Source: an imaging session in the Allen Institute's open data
# Motor cortex builds up for a reward it hardly has to earn, then quiets when the water comes

A mouse was given control of a water spout through a single neuron in its motor cortex, and it was rewarded on 68 of 74 trials. That looks like mastery. Yet on half of the rewarded trials the neuron produced no detectable burst. Its resting glow sat so close to the trigger level that the spout crept forward anyway, and the few failures came when the cell dimmed, probably by slipping out of focus.

The session therefore shows something it was not designed to show: what upper motor cortex does when a reward draws near largely on its own. About four in ten active neurons were busier during the approach than during drinking, whether or not the controlling neuron had helped. Their activity persisted through the first dry licks and fell away within a second after water arrived. The circuit was most active while the mouse was trying to get water and quietest while the tongue was working fastest.

## The circuit and the task

Layer 2/3 of primary motor cortex combines input from sensory cortex, frontal cortex and thalamus. Its excitatory pyramidal neurons connect with one another and drive the layer 5 cells that project to the brainstem and spinal cord. Their activity changes as animals learn movements, but it is usually hard to say which cells matter for the outcome. A brain-computer interface settles this by making reward depend on one chosen cell, the conditioned neuron.

In the published version of this task, mice roughly double that neuron's activity within 40 trials while most of its neighbours change little (Daie and colleagues, 2026, preprint). The trigger level is deliberately set at the cell's median resting brightness, as it appears to have been here.

The mouse was a female of four and a half months, sitting head-fixed in a tube. Her excitatory neurons made the calcium indicator jGCaMP8s, which brightens when a cell fires. A two-photon microscope imaged one plane, 140 µm deep in upper layer 2/3, 58 times a second for the 13 minutes of the task. The plane held 120 cell bodies with clear activity. Between them lay the neuropil, the mesh of axons and dendrites whose glow reflects the pooled activity of many cells.

Each trial began with the spout withdrawing and a tone. Whenever the conditioned neuron's brightness exceeded a threshold, the spout stepped toward the mouth, faster for a brighter signal. If it completed 13 steps within 10 s, the next lick released water. Around trial 12 the gain was lowered 2.3-fold, so that the same brightness moved the spout more slowly. The task followed 18 minutes of optogenetic stimulation in the same area. The records do not say how many earlier sessions the mouse had done.

All numbers below come from this one session. Percent changes in activity are changes in fluorescence relative to a cell's usual brightness.

## Half of the rewards came without a burst from the conditioned neuron

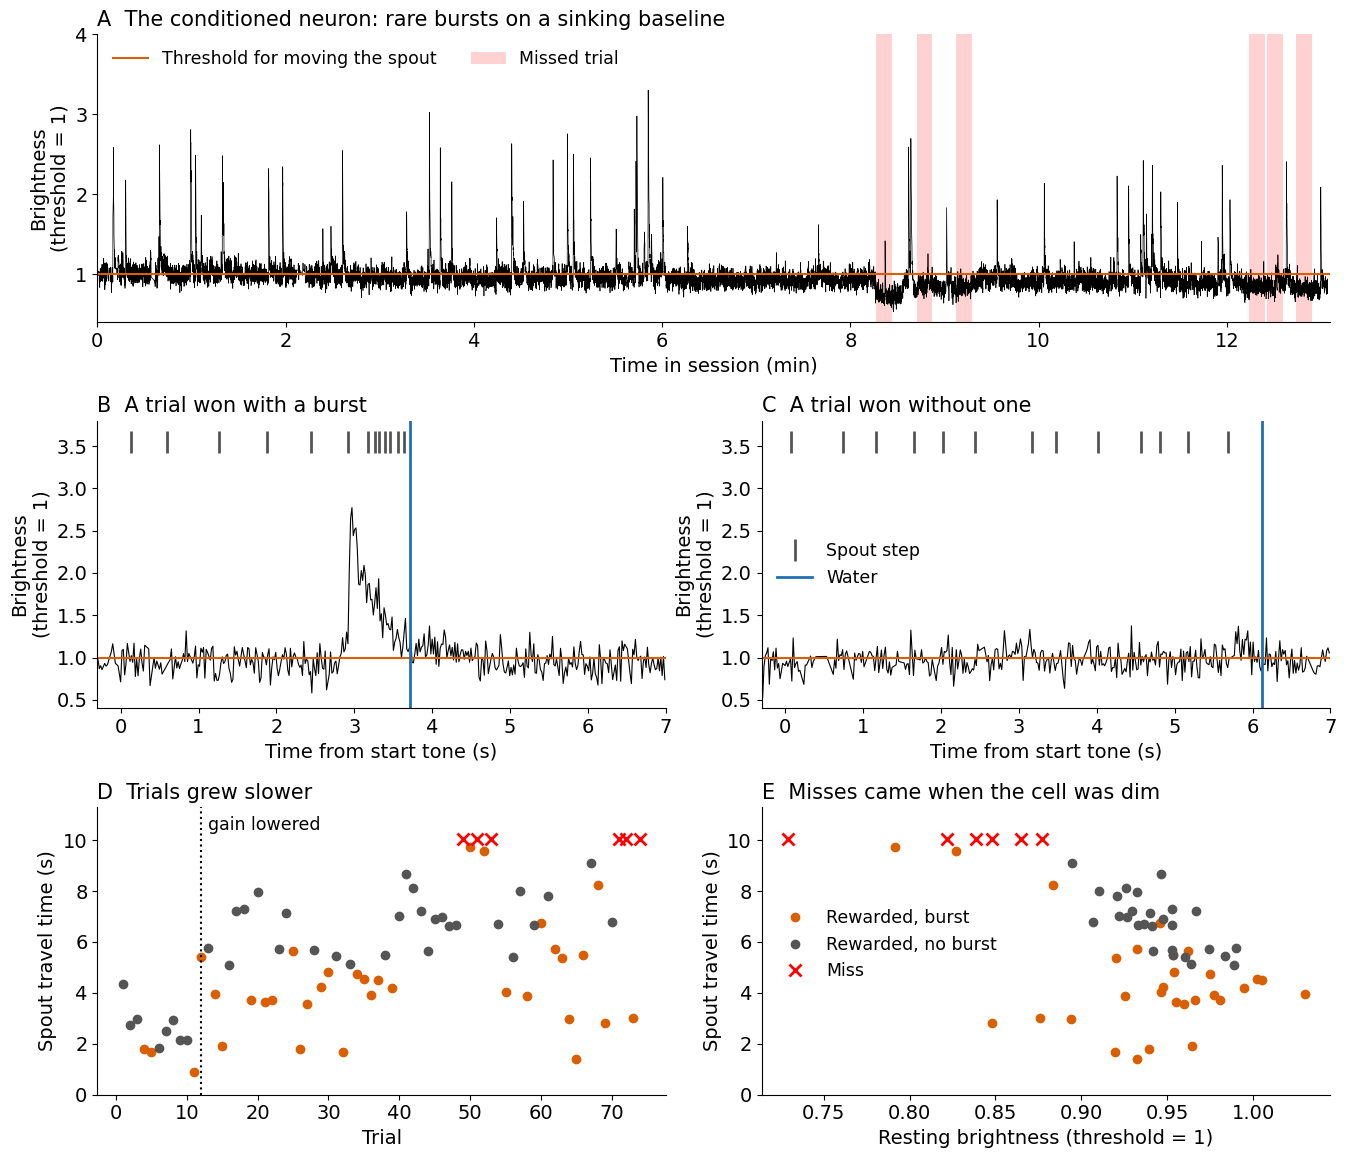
The conditioned neuron fired in rare, large events, presumably bursts of spikes. It produced 56 of them, about four a minute, and a typical one nearly tripled its brightness (panel A). Bursts did move the spout. Steps quickened about 0.4 s after a burst began, and at the lower gain the spout arrived in a median of 4.0 s on rewarded trials with a burst, against 6.8 s on those without (panels B and C).

But 6.8 s was well inside the time limit. On 35 of the 68 rewarded trials, nine of them in a row, the neuron made no burst during or just before the spout's journey. Counting smaller, doubtful events lowers this only to 32. Between bursts the noisy resting signal was above threshold 31% of the time, enough to advance the spout about twice a second even at the lower gain. Only 28% of steps came within two seconds after a burst.

The cell may not have been wholly idle on those trials. It was about 4.5% brighter during the approach than during drinking, or 2.5% after allowing for light from the surrounding neuropil, and a few unresolved spikes could account for that. Still, its signal crossed threshold 27% of the time even during drinking, against 39% during the approach. Most of the slow drive to the spout was there regardless of what the mouse was doing.

## The neuron showed no lasting learning, and the misses were probably optical

The neuron burst 4.9 times a minute while the spout was under its control and 3.7 times a minute otherwise, a difference within chance (p = 0.16), although counting smaller events widens it. Its average activity during trials showed no trend over the session (rank correlation 0.03).

There was a hint of early improvement. Its burst rate during trials rose from 5.6 a minute in the first 20 trials to 8.4 in the next 20. Over those 40 trials, its activity in the last second before water grew more steeply than that of 96% of the cells. The published median over the same span is 86%. The growth here was not statistically reliable, however, and the burst rate fell to 3.3 a minute for the rest of the session.

Performance meanwhile worsened (panel D). The spout's median journey took 2.2 s in the first 11 trials, 5.1 s in the 21 trials after the gain was lowered, and 6.8 s from trial 41 onward. The neuron's resting brightness sank by 12% from start to end, and on trials without a burst a dimmer cell meant a slower spout (rank correlation −0.7). All six misses fell among the ten trials in which the cell was dimmest (panel E). The other four were won with bursts.

The first cluster of misses shows the likely cause. About eight minutes in, the neuron abruptly dimmed by 23%. At the same time 49 of the 120 cells dimmed by more than a tenth and 22 brightened by as much, while the neuropil changed by only 3%. This is the pattern expected when tissue moves in depth, carrying some cells out of focus and others into it. Such movement is a known hazard of imaging awake animals (Ryan and colleagues, 2020).

A plausible reason for the lack of learning is that bursting paid poorly. A burst saved about three seconds but seldom decided whether water came. One short session cannot prove this, and the mouse may simply have needed longer.

## The surrounding circuit built up as the spout approached

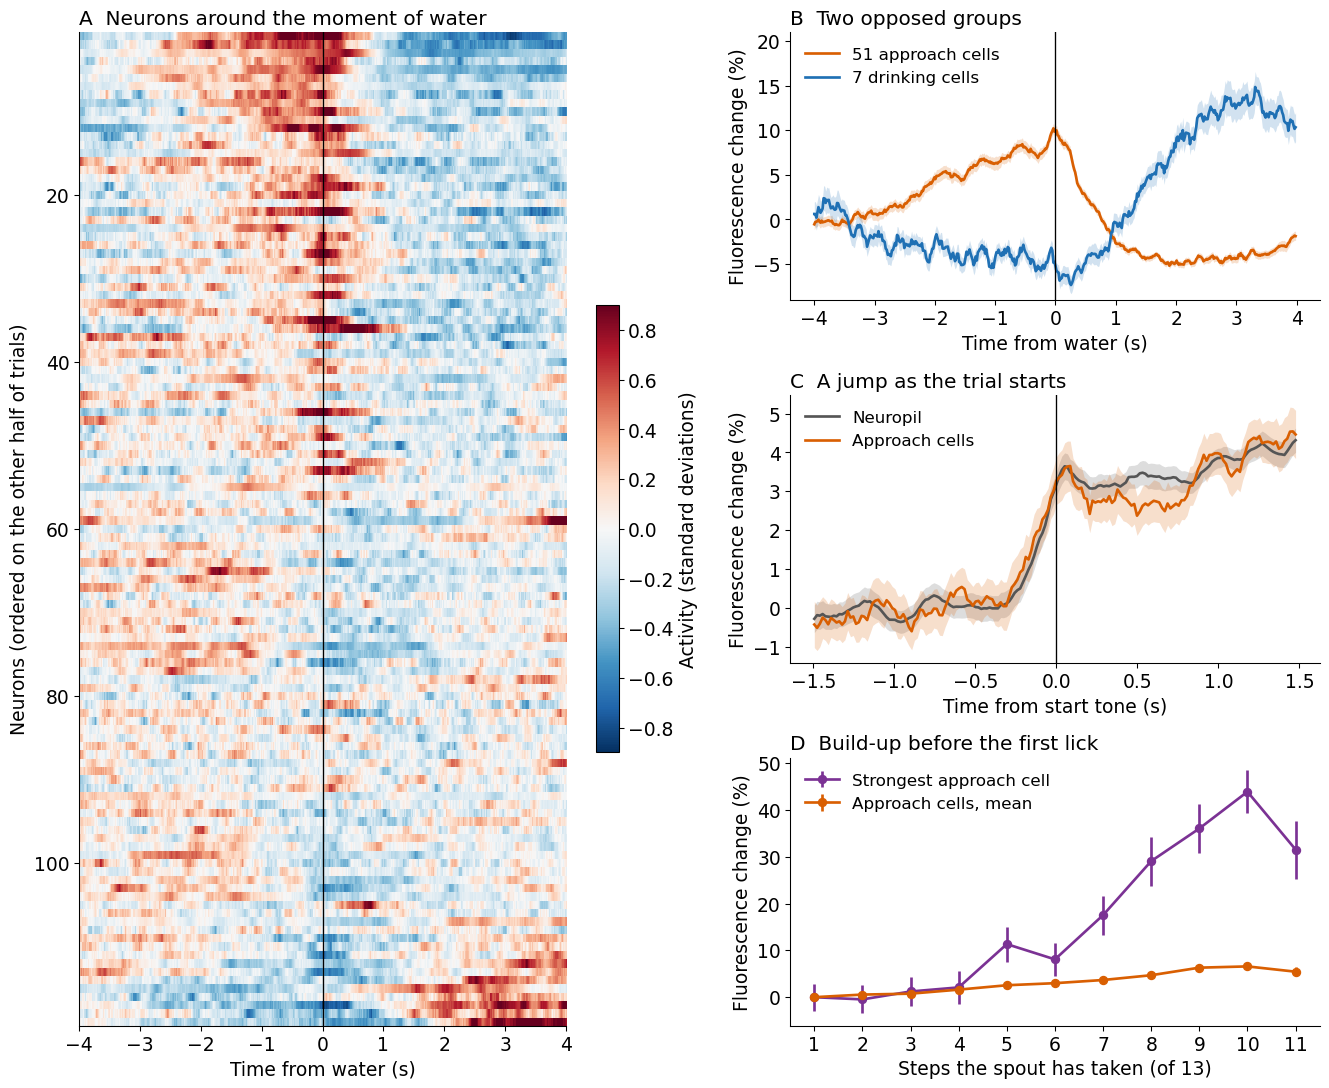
The wider population followed the trial closely. Of the 120 neurons, 51 (43%) were reliably more active in the two seconds before water than one to three seconds after it. Call these approach cells. Only seven, the drinking cells, did the opposite (panels A and B). The typical approach cell differed by 7% between the two periods, and the strongest by 51%. Across all cells, the time spent in clear calcium transients halved, from 5.5% during the approach to 2.7% during drinking.

The exact counts depend on how activity is measured. The harshest neuropil correction leaves 38 approach cells and raises the drinking cells to 17. Allowing for tissue movement leaves 45 and seven, and counting only clear transients leaves 25 and six. Approach cells outnumber drinking cells in each case, and the cells' preferences held from the first half of the session to the second (correlation 0.80).

The rise came in two stages. As the spout withdrew and the tone sounded, the neuropil jumped by 3.6%, half of what it would lose after water, and the approach cells by about 3% (panel C). This jump was diffuse, with only seven cells responding reliably on their own. Activity then grew over seconds, before the tongue had touched the spout. By the ninth of the 13 steps, approach cells had brightened by a further 6.5% on average and the strongest by 36% (panel D). About a dozen cells carried most of this climb, rising by some 15% while the other approach cells gained about 2%.

The strongest cell followed the spout more than the clock. It gained about 4% per step when elapsed time was held constant, and nothing per second when position was held constant. It and five other approach cells also brightened by 4 to 9% within 0.4 s of single steps. Neither in this cell nor in the group, however, could the spout's position be separated from the nearness of the first lick.

The pattern did not depend on the conditioned neuron's bursts. Approach cells differed between approach and drinking by 11.0% on trials with a burst and 10.6% on trials without, and the pattern across cells was nearly the same (correlation 0.88). The likeliest source is the mouse's own response to the approaching spout. In the published apparatus a pole on the spout lets the whiskers feel its progress, and here the brain jolted slightly after steps, as though the mouse twitched. No body or pupil measurements were available, and licks that fell short went unrecorded, so touch, expectation, arousal and small movements all remain candidates.

## Water, more than the first lick, ended the build-up

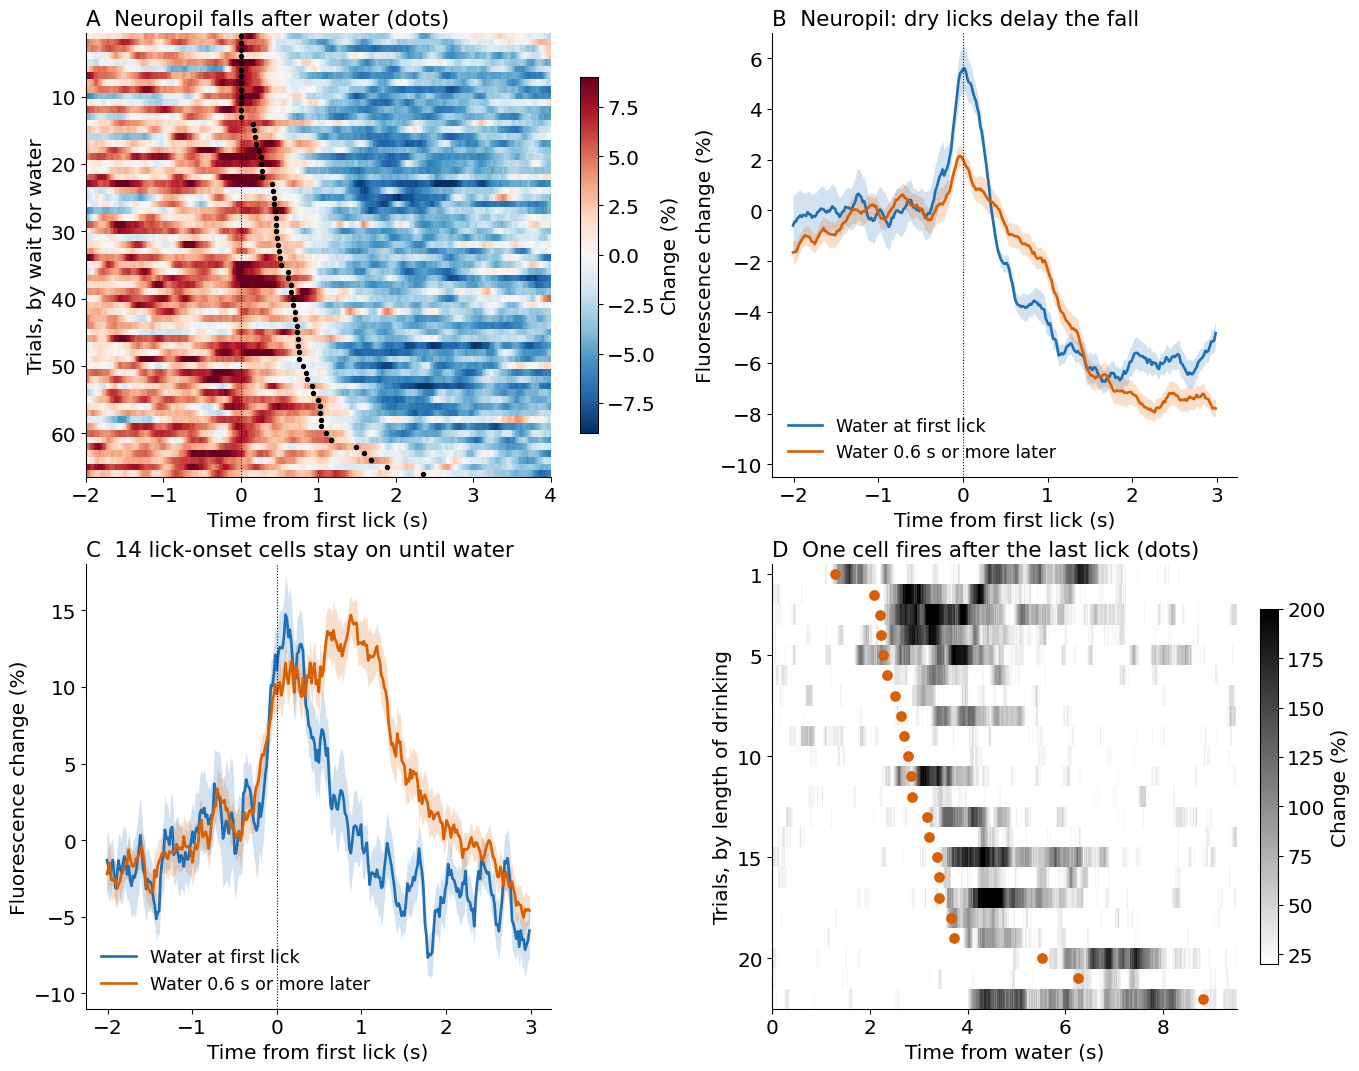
The fall after water was the most dependable event in the circuit. The neuropil dimmed by an average of 7%, and it dimmed on every one of the 66 rewarded trials examined. These exclude the first trial and one in which the mouse was slow to drink.

The mouse's impatience helps to show what triggered the fall. On 53 of the 68 rewarded trials she reached the spout with her tongue before it had finished its journey, and so began by licking a dry spout. The wait from first lick to water ranged from nothing to 2.4 s. If the start of licking quieted the circuit, the fall should have come at a fixed time after the first lick. Instead the approach cells mostly waited for the water. Each extra second of dry licking delayed their fall by 0.8 s (95% interval 0.5 to 1.0), and they were halfway down about 0.7 s after water.

The neuropil followed both events (panels A and B). It was halfway down a median of 0.38 s after water, but each second of dry licking delayed its fall by only about 0.5 s (0.2 to 0.7). On the longer waits it slid 3% from a peak at the first lick, then lost another 6% once water came.

Water usually followed the spout's arrival within a fraction of a second, but the slow trial separates the two. The spout arrived, and the mouse left it untouched for ten seconds. The neuropil sagged by about 2% during the wait, then dropped a further 6% when she drank. Five of the six time-outs were also followed by a dip, on average less than half as deep as the one just after water. The fall may therefore mark the end of an attempt, with water and the switch to steady drinking as the most decisive ending.

Two mechanisms could produce it. The input that sustains preparation could be withdrawn once the goal is reached, or local inhibitory neurons could be recruited. Other work shows that inhibitory cell types in motor cortex respond to reward, and that pyramidal neurons lose their reward responses as a reward becomes familiar (Lee and colleagues, 2022). Inhibitory cells were not imaged here, so either explanation is a guess. Changes in blood volume can also dim the neuropil, but they would not readily explain why some cells brightened as their neighbours fell quiet.

## Some cells were active for licks that sought water

Fourteen neurons (12%), eleven of them also approach cells, added a sharp rise around the start of licking (panel C). They reached half of their response 0.1 to 0.2 s before the tongue first touched the spout, and brightened by about 13%.

When the first lick brought water, their activity was a brief pulse. When the spout stayed dry, it became a plateau that lasted until water came. Whatever the wait, it had halved about half a second after water. The pattern held on trials not used to pick the cells.

These cells cannot simply be counting tongue movements. The tongue touched the spout about 4.0 times a second during dry licking and 6.7 times a second during drinking, so they fell quiet as licking sped up. One reading is that they take part in the effortful, aimed reach toward a spout that is still slightly too far away. Steady drinking is a rhythm that brainstem circuits are known to generate, and it may need less from this patch of cortex.

This finding needs more caution than the others, because the tissue itself appeared to shift slightly in depth with a similar time course. Twenty-two cells brightened and at least as many dimmed, and the fourteen are those whose rise remained after allowing for movement. The estimated shift accounts for about 2 of their 13 percentage points.

## A few cells took over during drinking, and one marked its end

The seven drinking cells did not give a prompt reward response. They were at their lowest around the moment of water, reached half of their rise 1.5 s later, and peaked between 1.9 and 3.7 s. Their timing fits sustained consumption better than the detection of water. They might be driven by swallowing or by sensation from the mouth, or be released from inhibition as the approach cells go quiet.

Another neuron was tied to the moment drinking stopped (panel D). On 22 trials the mouse clearly finished licking before the next trial began. The cell switched on around the last lick in 17 of them, typically a quarter of a second after it, although that lick could come anywhere from about one to more than five seconds after water. In the 44 trials in which the mouse was still licking as the trial closed, the cell had become active in only four. It was also quiet just before each of the five trials that followed a miss, when there had been nothing to drink. It therefore followed the end of drinking more closely than the time since reward or the coming tone. Three other cells showed smaller rises at the same moment.

Cerebellar Purkinje cells are known to change their firing ahead of the end of a licking bout (Gaffield and colleagues, 2022). This cortical cell mostly came after the last lick, so it is unlikely to be the command to stop. It more probably reports the stop or belongs to the next action, such as closing the mouth or resettling the paws.

## Neighbours shared a little activity but not their roles

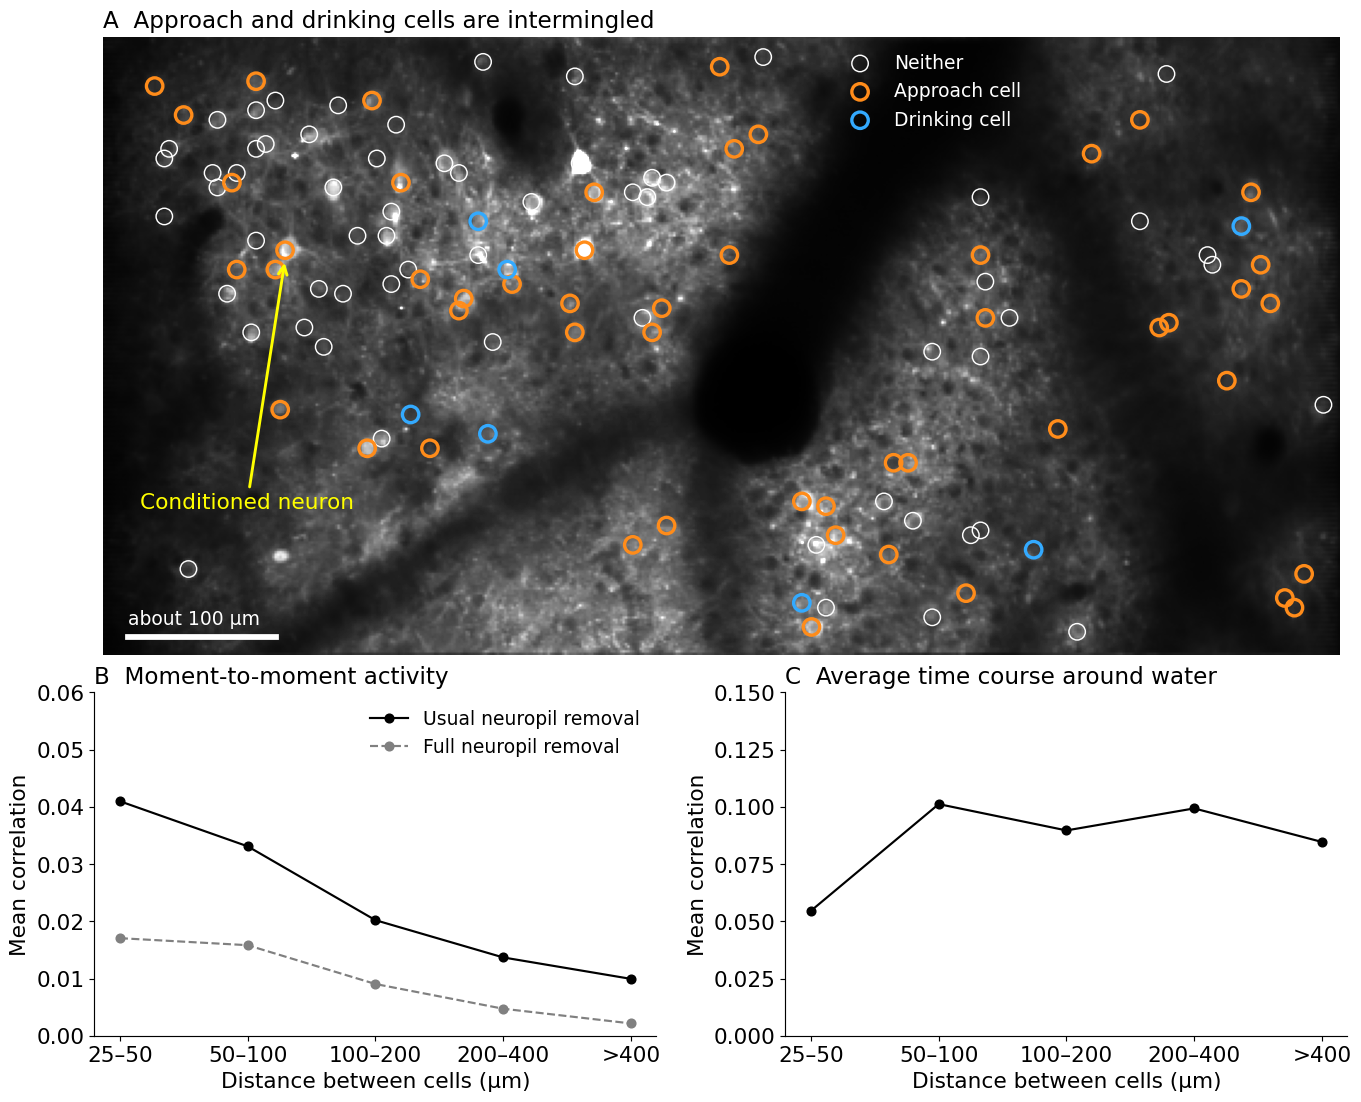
Approach cells were spread across the whole field, and each drinking cell lay within about 55 µm of one (panel A). Distances here are approximate because the image scale had to be inferred.

Nearby cells fluctuated together only weakly. Their moment-to-moment correlation averaged 0.04 at 25 to 50 µm and 0.01 beyond 400 µm. Full removal of the neuropil signal lowered these values to 0.017 and 0.002 but kept the decline with distance (panel B). The similarity of two cells' average time course around water stayed between about 0.05 and 0.10, with no clear decline with distance (panel C).

This would be expected if the trial-related signals arrive through widely spread inputs that each cell samples in its own way, while local connections or shared local input add a faint common fluctuation.

The conditioned neuron was similarly independent. Its median correlation with the other cells was 0.004. Only one of the other 119 reliably brightened with its bursts, and that one was directly adjacent, where stray light is a sufficient explanation. Its bursts were not part of any population event large enough to see in this plane.

## What the session adds

Two nearly separate processes ran in this patch of cortex. One neuron fired sparse bursts that hurried the spout but were seldom needed. Around it, a large minority of cells went through a stable cycle. They rose a little as the trial began, about a dozen built up as the spout neared, some added a push for the first licks, and they gave way after water to a few cells active during drinking and at its end.

That cycle needed no bursts from the conditioned neuron and came with no lasting change in it. In this mouse, neither a 92% success rate nor strong task-related activity in motor cortex showed that the animal had learned to control the cell.

